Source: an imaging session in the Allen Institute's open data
# At rest, primary visual cortex is busiest between the pictures

While this mouse sat still, most imaged neurons in its primary visual cortex were more active in brief grey pauses than in front of a high-contrast moving pattern. Each pattern pushed the circuit down, and each pause let it climb. When the animal ran, the same pattern could raise activity instead.

This matters for the question the experiment asked: does visual cortex notice when a rhythm is broken? A missing stimulus was followed by a large wave of activity that looks like surprise. Most of the cells in that wave were continuing a climb they begin after every stimulus. About one neuron in ten responded three times as strongly to a pause in a steady rhythm as to a pause in an irregular one. But the steady rhythm also packed in more stimuli, so even this may be an after-effect.

## The circuit and the experiment

Primary visual cortex (V1) receives the eye's signals through the thalamus and passes them to higher areas, including the neighbouring lateromedial area (LM). In both areas, firing reflects a balance between excitation and inhibition, which shifts with the size of a stimulus, its recent history and the animal's state. Theories of predictive processing add that cortex should signal departures from what it expects, including departures in time.

In this Allen Institute OpenScope session, a 16-week-old male mouse watched a screen for 73 minutes, with no task or reward. It was free to run on a disc and did so 23% of the time. Its neurons carried the calcium indicator jGCaMP8s, concentrated in their cell bodies. The label covers excitatory and inhibitory cells alike, so the two cannot be told apart here. Two-photon imaging followed 1,037 neurons in V1 and 976 in LM, about 9.5 times a second, at four depths from roughly 65 to 395 µm. Activity is given as the percentage change in fluorescence (ΔF/F), an indirect measure of firing.

The main stimulus was a full-screen grating of drifting vertical bars, shown for 0.37 s. Three kinds of block matter here:

- **Steady.** For 27 minutes the grating repeated with grey gaps of 0.33 s. Occasionally the gap was 0.13, 0.48 or 1 s, or a grating was left out, which also made a gap of about 1 s. Only 3% of gaps were this long.
- **Irregular.** For six minutes the same grating came at unpredictable intervals, and 48% of gaps lasted 0.9 s or more.
- **Mixed.** For six minutes before and after the steady block, the rhythm was the same but the bars moved in 14 directions, or sometimes stood still. Omitted gratings made 6% of gaps long.

Other blocks showed gratings without gaps, a synthetic noise film and small grating patches. The circuit was ordinary in most respects. Responses rose within about 0.1 s, some 70% of cells in each area distinguished directions of drift, and both areas represented regions near the centre of the screen.

## 1. At rest, most of V1 prefers the grey gap to the grating

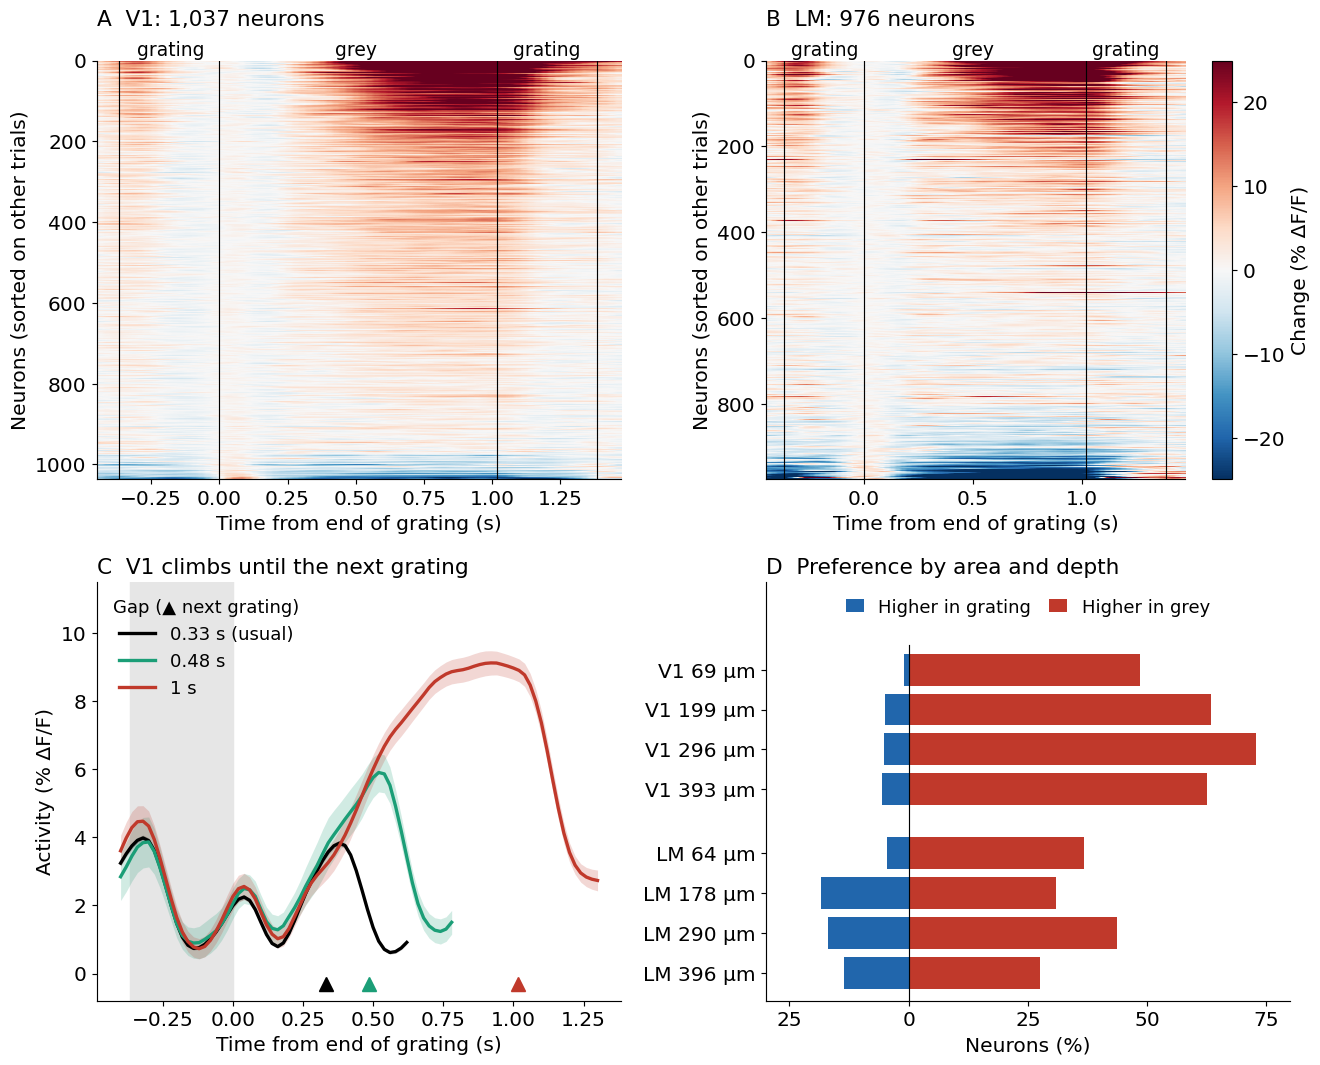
During long gaps in the steady block, with the mouse still, 65% of V1 neurons were more active in the grey than at the end of the preceding grating. Only 5% showed the reverse (panels A and D). Mean V1 activity rose from 1.6% to 8.6% ΔF/F, and it rose in 49 of 52 gaps. The preference for grey was most widespread at 296 µm, probably near the thalamic input layer, where 73% of cells shared it. LM was more evenly divided, with 34% preferring grey and 14% the grating (B).

The preference was stable: 97% of cells identified on half the trials kept it on the other half. Its exact extent is less certain, because cell bodies pick up light from the surrounding tissue, which behaved in the same way. Subtracting more of that background lowers the share to about half. With all of it subtracted, a deliberately harsh step, grey-preferring V1 cells still outnumbered grating-preferring ones by 36% to 8%.

These were working visual neurons. Of the grey-preferring V1 cells, 91% responded reproducibly to the film. A small grating patch over their part of the visual field raised their mean activity slightly, by 1.2% ΔF/F. Yet none of the 14 full-screen directions brought the V1 average near its level in grey: they gave 0.2–2.7%, against 6.3% in the gaps of the same blocks. Stationary bars allowed more activity than the same bars drifting (4.2% against 1.6%).

Weak excitation by a small pattern and suppression by a large one suggest surround suppression, although the patches also had finer bars. Most neurons in awake mouse V1 respond less to large stimuli than to small ones (Ayaz and colleagues, 2013), and somatostatin-expressing inhibitory cells are a known contributor. That is a plausible mechanism here, but inhibition itself was not measured.

## 2. The response to a missing grating begins before anything is missing

When a grating ended, V1 first dipped, reaching a low after 0.15–0.2 s. It then climbed, passed halfway at 0.45 s, and levelled off near 0.9 s (panel C above). Ordinary, slightly long and very long gaps all followed the same path until the next grating cut the climb short. Of the grey-preferring cells in both areas, 85% were already rising within the ordinary 0.33 s gap.

The climb did not need a rhythm. It was smaller in the irregular block, but at matched pupil size 44% of V1 cells still preferred grey and 5% the grating. For most cells, then, the "omission response" is probably the usual aftermath of a grating, allowed to run longer. Huang and colleagues (2026) reached a similar conclusion about ramping activity in other visual and parietal areas.

Much of the climb may be a rebound above the resting level, on top of release from suppression. The session had no long blank. But near its end, when the screen was grey apart from a small distant patch, resting V1 averaged only 2.8% ΔF/F, much closer to the grating's 1.6% than to the gap's 8.6%.

Ramping through omissions is best known in VIP cells, a small inhibitory class, and was not prominent among excitatory cells in mice viewing natural images (Garrett and colleagues, 2020). Here it involves far too many cells to belong to one inhibitory class. Many must be excitatory.

## 3. Running can reverse the sign of the V1 response

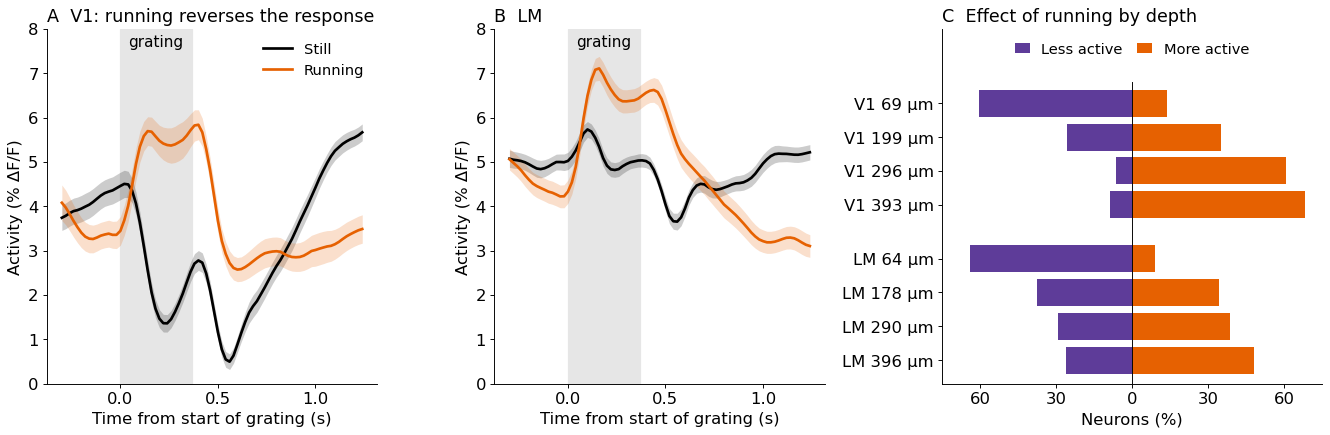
The irregular block held enough long gaps to compare rest with running. At rest, V1 activity was 1.9% ΔF/F at the end of the grating and 5.3% in the grey. During running the order flipped, to 5.0% and 3.3% (panel A). For equal numbers of trials, grey-preferring cells outnumbered grating-preferring ones by 26% to 4% at rest, and were outnumbered by 9% to 24% during running. LM, nearly balanced at rest, became clearly driven by the grating (B).

Some individual neurons changed sides. Of 574 V1 cells that preferred grey at rest in this block, 73 significantly preferred the grating during running, and 74 still preferred grey. None of the 65 grating-preferring cells switched the other way. The resting circuit also dipped about 0.2 s after both the start and the end of each grating. Running removed the first dip almost entirely.

A dilated pupil without running weakened the preference for grey but did not reverse it, although the pupil was wider still during running. Nor did running always reverse it. In the steady block, V1's rise in the gap shrank from 7.0% to 1.6% but stayed positive on average, over only 13 running trials.

Locomotion is known to weaken surround suppression (Ayaz and colleagues, 2013). If the resting response is a sum of excitation and slightly stronger suppression, such a change would be enough to flip its sign. A description of these cells as "suppressed by gratings" therefore holds only for a given behavioural state.

## 4. Running quiets many shallow cells and excites many deep ones

Running did not lift all layers together (panel C above). At 69 µm in V1, 60% of neurons became less active with running and 14% more active. At 393 µm the proportions were 9% and 68%. LM had a similar gradient, with 64% of its shallowest cells suppressed, against 26% of its deepest. The deep excitation depended on the stimulus: in the irregular block, running raised deep V1 activity during gratings but lowered it in the grey.

Brain movement or blood flow could dim a shallow plane, and the baseline there did fall by up to about 1%. But suppressed shallow cells also produced fewer sharp calcium transients, at about 50% of their resting rate in V1 and 40% in LM, in periods not used to identify them. Cells lying over no neuron in the simultaneously imaged deep plane were suppressed about as often, which argues against leakage. The quieting is firmer in LM. Judged by inferred firing alone, its shallow cells split 45% down to 19% up, whereas V1's split evenly, about 30% each way.

Shallow V1's summed calcium events actually rose by a third or more, and a single neuron supplied over half of that increase. Running thus concentrates activity at the top of the cortex in fewer neurons. One guess is that inhibitory cells in or near layer 1, recruited during arousal, hold the rest down.

## 5. One neuron in ten responds more to a pause in the steady block

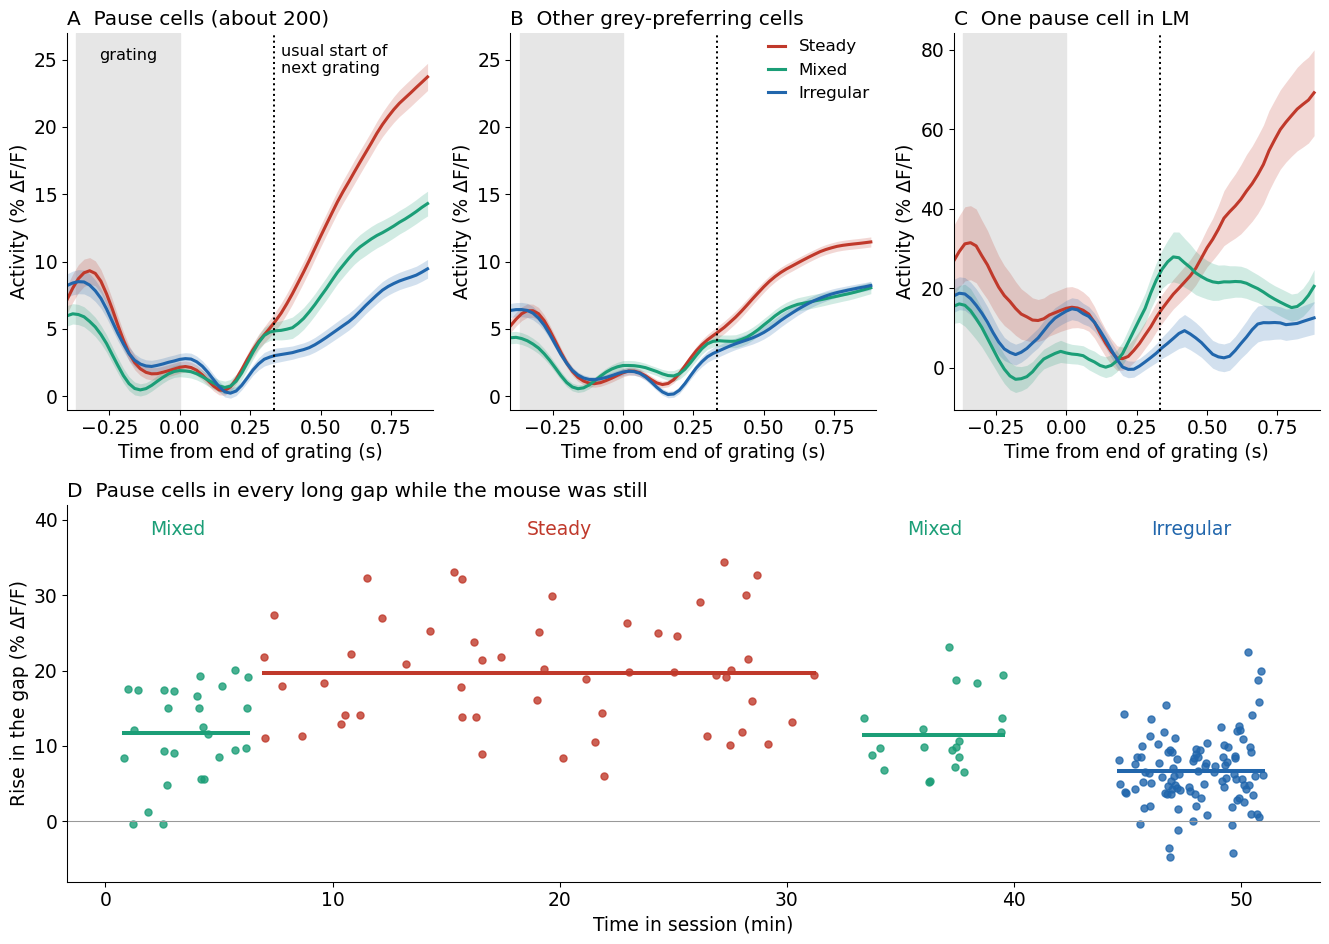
The climb was not the same in every block. With the mouse still and pupil size matched, 203 grey-preferring neurons rose significantly more in the long gaps of the steady block than in those of the irregular block. Only 11 cells met the opposite criterion, and none did when block labels were shuffled. I will call the 203 "pause cells".

On trials not used to identify them, pause cells rose by 19.7% ΔF/F in the steady block and 6.3% in the irregular block (panel A). The irregular climb was partly just slower, reaching 12% in 1.5 s gaps. These cells are probably the end of a continuum, since the other grey-preferring cells showed a milder difference, 9.7% against 6.4% (B). One striking LM neuron rose by 48% in the steady block and on average not at all in the irregular one (C).

V1 held 112 pause cells and LM 91. They made up 9–15% of neurons at the two middle depths and 3–7% at the deepest. The shallowest LM population, taken whole, rose by 4.4% in steady-block gaps and 0.0% in irregular ones.

Simple fading of the recording is an unlikely cause. Pause cells responded equally in the mixed blocks before and after the steady block, at 11.7% and 11.5% (D), and 92% of them still followed the film later on. The difference between blocks survived allowance for eye position. It also held during running, at 9.7% against 0.1%.

These cells behave much as a detector of broken expectation should. They respond most when both the pattern and its timing have been predictable, less when only the timing has, and least when the timing has not. Responses at the time of an omitted stimulus have been reported in V1 after days of training (Knudstrup and colleagues, 2024, a preprint). Three observations complicate that reading, though none rules it out.

First, the response did not grow. The first four resting responses, 38–84 s into the steady block, already averaged 19.6%, and the three thirds of the block gave 20.7%, 18.2% and 20.2%. By 38 s, however, the mouse had seen some 50 repeats, after six minutes of the same rhythm in the mixed block.

Second, activity in the two blocks began to separate about 0.2 s into the gap, before the next grating was due. Most of the difference developed later, but its start cannot be a reaction to the missing grating.

Third, the rise varied with horizontal eye position, as a sensory response might. This held in the steady block (rank correlation −0.48) but not in the others.

The rival explanation is an after-effect. Gratings filled 51% of the time in the steady block and 31% in the irregular block, so the steady block should build up more adaptation and leave a larger rebound. The mixed blocks were as dense as the steady one but spread that adaptation over many directions, which would give an intermediate response. Any such effect must build slowly: after 13 three-second stretches of the irregular block that were as dense as the steady one, pause cells rose by only 8%.

A more specific guess is an afterimage. Each grating drifted through only about three-quarters of a cycle, so identical repeats could leave faint stationary stripes on the retina. Support for this is weak. Pause cells were more active with stationary bars than drifting ones (6.7% against 1.5%), but so, in similar proportion, were other grey-preferring cells (4.3% against 1.2%).

The session shows that pause cells carry information about the recent stimulus history. It cannot show that they carry a prediction.

## 6. Grating-driven cells register repetition but barely register mistiming

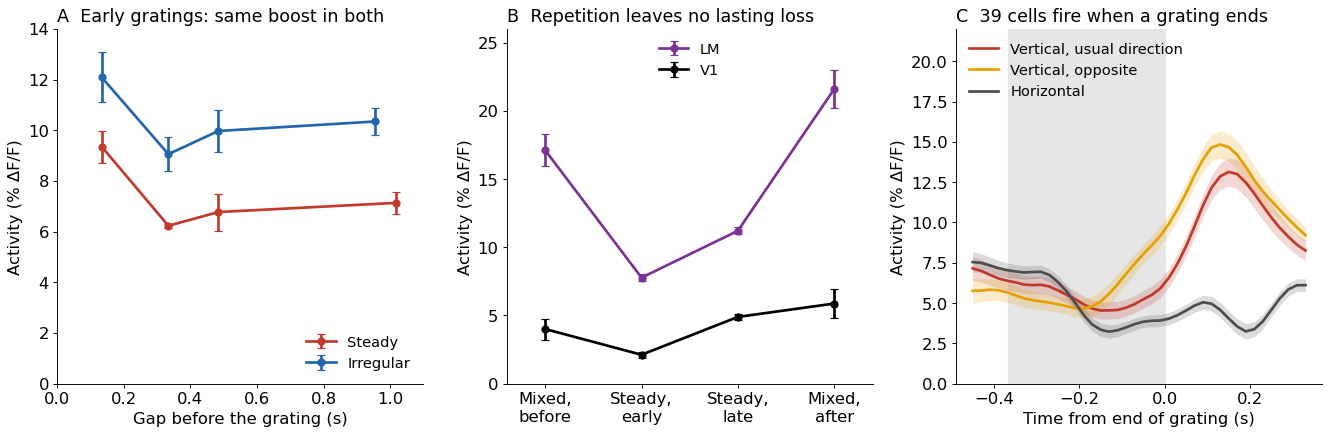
The minority of cells that the vertical grating excited offer a second test of temporal surprise. In 194 such cells, identified in a separate block, activity during an early grating was 9.4% ΔF/F instead of the usual 6.2%. But the same short gap gave the same boost in the irregular block, from 9.1% to 12.1% (panel A). Calcium left from the previous grating probably explains much of this. No neuron in either area showed a detectable effect specific to the steady block after the 0.13 s or 0.48 s gap. After the 1 s gap, only about 30 of 2,013 did, mostly pause cells, whose activity had probably not yet decayed.

Repetition had a larger effect (B). At rest, the LM cells gave 17.1% when the vertical grating was one direction among many. They fell to 7.8% in the second and third minutes of the steady block, then hovered near 9% for some 20 minutes. The higher average of its last five minutes, 11.2%, came mostly from the final two, when the pupil widened. When mixed directions returned they gave 21.6%. The V1 cells followed a similar course at a lower level.

More than 2,000 repeats therefore left no lasting loss. This fits short-lived adaptation that is specific to the stimulus. Arousal probably contributes to the late rise, since the pupil was also wider in the final mixed block.

## 7. A few cells mark the end of a particular pattern

Thirty-nine neurons, 2% of the total, did something different from the slow climb. They gave a brief burst that peaked a median 0.18 s after the vertical grating ended, just when the V1 population was at its lowest, and then fell back although the screen stayed grey. Twenty-seven were in LM.

Their burst depended on what had disappeared (panel C above). In the mixed blocks they rose by 6.0% ΔF/F after the usual vertical grating and 4.5% after vertical bars moving the opposite way. After the two horizontal gratings they rose by only 1.0% and 0.1%, and after stationary vertical bars by 1% or less.

The mechanism is open. When a bright bar gives way to grey, that spot darkens, so a vanishing grating briefly acts like its own negative and could excite cells tuned to bar position. But during continuous drift these cells followed bar position no better than other neurons. They may instead rebound from inhibition tuned to moving vertical bars.

## What this circuit does with a pause

In this mouse, a pause had three effects. A few cells briefly reported which pattern had vanished. A large population, dominant in resting V1, climbed for most of a second, probably through release from suppression and rebound. Within that population, pause cells rose further when the preceding stimulation had been dense and regular. Together they make cortical activity during a blank screen informative about what was shown and how long ago it ended.

All of this comes from one session, with the blocks in one fixed order and the irregular block late. Telling expectation from after-effect would take an irregular block with as much grating time as the steady one, and gratings that start in a different position each time. Huang and colleagues, whose irregular gaps were centred on the regular one, found nearly identical responses in both contexts. If pause cells kept their preference for the steady rhythm under such conditions, the case for prediction would be much stronger.

